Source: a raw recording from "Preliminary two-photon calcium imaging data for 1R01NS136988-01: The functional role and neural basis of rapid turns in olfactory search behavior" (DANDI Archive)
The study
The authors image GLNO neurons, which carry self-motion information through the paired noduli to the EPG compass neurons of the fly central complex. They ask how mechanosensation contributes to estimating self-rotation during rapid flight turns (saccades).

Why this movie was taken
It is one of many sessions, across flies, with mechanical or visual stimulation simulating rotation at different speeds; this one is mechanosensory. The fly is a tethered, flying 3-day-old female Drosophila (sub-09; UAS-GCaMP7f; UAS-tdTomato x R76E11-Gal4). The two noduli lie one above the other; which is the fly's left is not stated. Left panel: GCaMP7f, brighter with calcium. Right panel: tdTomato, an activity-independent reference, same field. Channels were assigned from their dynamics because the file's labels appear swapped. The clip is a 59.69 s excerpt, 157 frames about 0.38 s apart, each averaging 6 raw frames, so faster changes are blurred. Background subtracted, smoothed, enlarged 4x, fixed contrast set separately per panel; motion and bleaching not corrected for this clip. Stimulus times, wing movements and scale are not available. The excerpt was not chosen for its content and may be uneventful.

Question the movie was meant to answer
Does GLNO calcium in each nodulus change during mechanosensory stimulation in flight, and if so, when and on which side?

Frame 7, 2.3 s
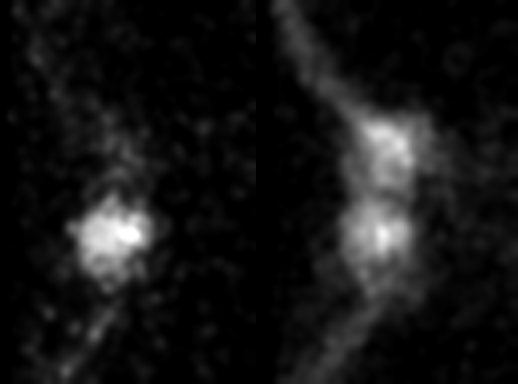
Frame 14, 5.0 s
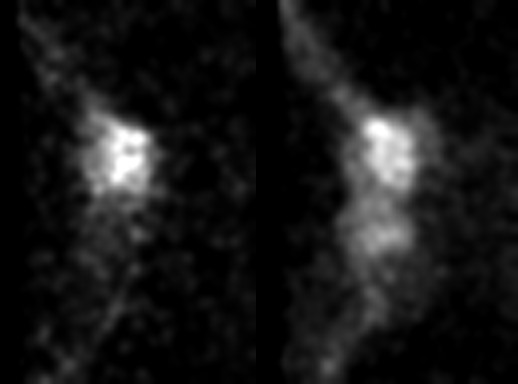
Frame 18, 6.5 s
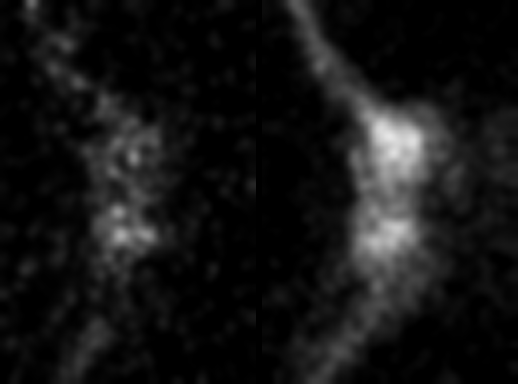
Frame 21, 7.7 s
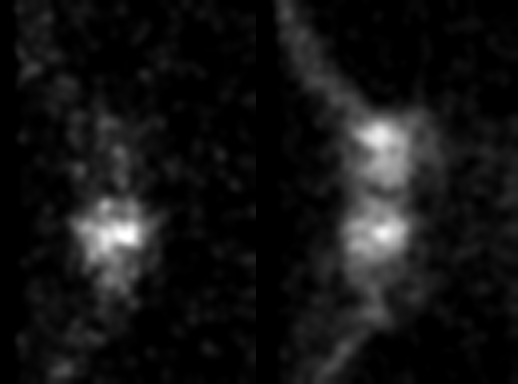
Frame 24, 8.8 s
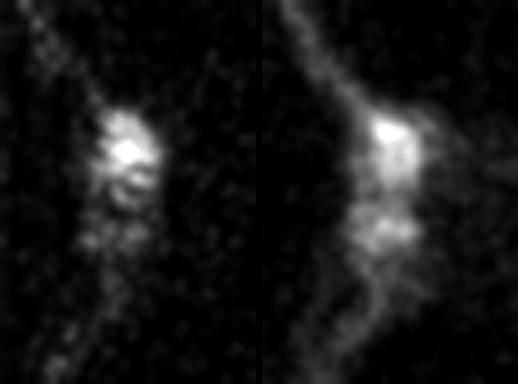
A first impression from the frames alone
A hidden clock of about 2.4 s may underlie the apparently irregular switching. The notes call the episodes irregular because they examined each side separately. When the noted strong onsets and re-surges are pooled regardless of side, many fall about 2 to 2.7 s apart: roughly 2.1 lower, 4.8 upper, 7.4 lower, 9.6 lower, 11.9 lower, 16.5 upper, 18.4 upper, 21.0 lower, 23.6 upper, 26.4 upper, 28.6 lower, 30.4 upper, 33.3 upper, 36.3 lower, 38.3 lower, 40.9 lower, 43.2 upper, 45.6 lower, 48.4 upper, 50.3 lower, 52.8 upper. Most lie within about half a second of a 2.4 s grid starting at 2.1 s. The exceptions are onsets near 8.6, 34.1 and 55.9 s, and empty slots near 14.1 and 57.3 s. Inference: a repeated stimulus with varying direction could hide its regularity this way. Off-grid events could be self-generated turns. Caution: the grid was chosen after seeing the data, onsets are known only to about one frame, and slow recovery in any alternating circuit could give similar spacing.

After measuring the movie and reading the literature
Pooled left-right bursts loosely keep 2.4-second time
In one of six flies, calcium rises that switch irregularly between two turn-signalling brain compartments start near the ticks of a shared 2.4-second beat more often than chance (about 16 of 25 rises), but the cause is untested, many rises miss the beat, and no other fly shows it.

The tests that would decide this, alignment to the stimulus log and wing record and phase-locking over the whole session, cannot be run here. What follows concerns timing in one clip; its cause is untested.

GLNO neurons carry self-rotation signals into the noduli. In this flying fly the two noduli brighten in large alternating episodes (r=-0.65). The first reader proposed that onsets pooled across sides follow a 2.4 s beat. The hand-picked list does not prove it: shuffled intervals match it 13% of the time.

Automatic detection supports a looser version. About 16 of 25 onsets (15/29 to 16/23 by threshold) fall within 0.4 s of a 2.42 s tick, and a third of ticks are empty. Period-searched p is 0.17, 0.030 and 0.017 across thresholds. Weighting rises by size gives R=0.48, p=0.001, with similar phase in all thirds; corrected for six movies p=0.006. Normalisation does not change this, and autoregressive surrogates never reach it. At the fixed period, each half's phase predicts the other, and lower-side phase predicts upper-side onsets at two of three thresholds.

Several results go against it. None of five other movies shows a best period near 2.4 s, including both other mechanosensory flies, although power for so loose a clock is only 38% per clip. Removing the five most on-beat rises of 37 loses significance, a biased test, but it shows that few rises carry the result. Unweighted rises pass only 5 of 12 tests. A half-clip period does not transfer. The dim tracts show nothing, and the shuffle test is mildly liberal.

Artefact is unlikely. Six-frame averaging blurs rather than creates the period. An apparent 2.4 s image motion was green leaking into red and vanished after correction. Unregistered boxes agree. Excerpting is a real limit: 60 s may hold a coincidence.

After off-grid rises the old beat predicts the next rise better than a reset does (p 0.012-0.030), which favours an external clock, but the test is partly circular with 6-12 events.

No paper exists yet, and the record gives no stimulus times. The nearest opened paper, PMC5440168, reports flip-flopping between noduli in P-EN neurons of walking flies. What is left as new is only the loose pooled timing in GLNO of one flying fly. Free-flight turns are reported as scale-free.

My inference: a programmed stimulus of varying side mixed with other events (about 40%), closely followed by chance (38%). If it is the stimulus, the finding decodes this recording but is biologically ordinary.

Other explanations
(1) Chance from an irregular process, about 38%. For: one 60 s clip, grid chosen after seeing it, 0 of 5 others agree; a few large rises carry it; the refitted half period fails; the shuffle test is mildly liberal. Against: corrected p=0.006; agreement across normalisations.

(2) Endogenous loose turning rhythm, about 14%. For: no wing or stimulus record excludes it. Against: phase kept for about 24 cycles; free-flight turn intervals are reported as scale-free, not periodic (PMC1831497).

(3) Slow recovery in an alternating circuit, about 7%. For: mean pooled interval is about 2.4 s, sides alternate. Against: pooled intervals vary widely (CV 0.44); simulated renewal trains at that CV reach R>=0.48 in 2%; autoregressive surrogates never did; reset predicts worse than the clock, with the circularity noted.

(4) Motion or bleed-through, under 1%. A raw 2.4 s shift peak vanished after bleed correction (p=0.61, 0.87); unregistered green boxes give the same result.

(5) Projection, averaging or excerpting. Six-frame averaging and 1.2 px smoothing blur onsets to about 0.38 s, which weakens rather than creates a 6.3-frame period, and all movies share it; there are no duplicated frames. No depth projection is stated. Excerpting matters more: the clip is 942 of 2275 raw frames, so a 60 s coincidence cannot be checked against the rest. This is part of (1).

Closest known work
Nearest: PMC5440168 (Angular velocity integration in a fly heading circuit, eLife 2017; passages opened). Same: two-photon calcium in paired noduli with 'apparent flip-flopping of activity between the two noduli' as the fly turns (Figure 2 by its caption). Differs: P-EN not GLNO, walking in darkness not flight, no pooled beat in the passages read. Left as new: only the loose 2.4 s pooled timing in GLNO of one flying fly, cause unknown.

PMC6283239 (nodulus neuron catalogue, J Comp Neurol 2018; passages opened). Same line R76E11 and the LAL-gall-NO1 neuron, ipsilateral with boutons in NO1. Differs: anatomy only.

PMC1831497 (free-flight saccade intervals, PLoS One 2007; passages opened). Timing of spontaneous turns, described as scale-free; behaviour only.

PMC10769041 (saccades in yaw gaze stabilisation, 2023; abstract only). Saccade-triggering model; no GLNO imaging.

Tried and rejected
Image motion as an independent readout of the stimulus: raw shifts peaked near 2.4 s, bleed-corrected estimates did not (p=0.61, 0.87).
The reader's own 21-onset list as proof: p=0.13 under interval shuffling.
A 4.8 s period in 16171131 as replication: p=0.04 uncorrected, unstable across settings, no 2.4 s component.
Each side alone: period-searched p 0.032-0.70 upper (the 0.032 is at 1.90 s, not 2.4 s), 0.20-0.31 lower.
Input tracts as a second readout: no peak, p=0.53; dim signal, so weak evidence.
Return to the beat after off-grid rises as proof of an external clock: favourable p 0.012-0.030, but partly circular and n=6-12.
A strict clock: a 0.1 s jitter clock gives median R 0.70, against 0.48 observed.
Full-session test, stimulus log and wing alignment: cannot be run.

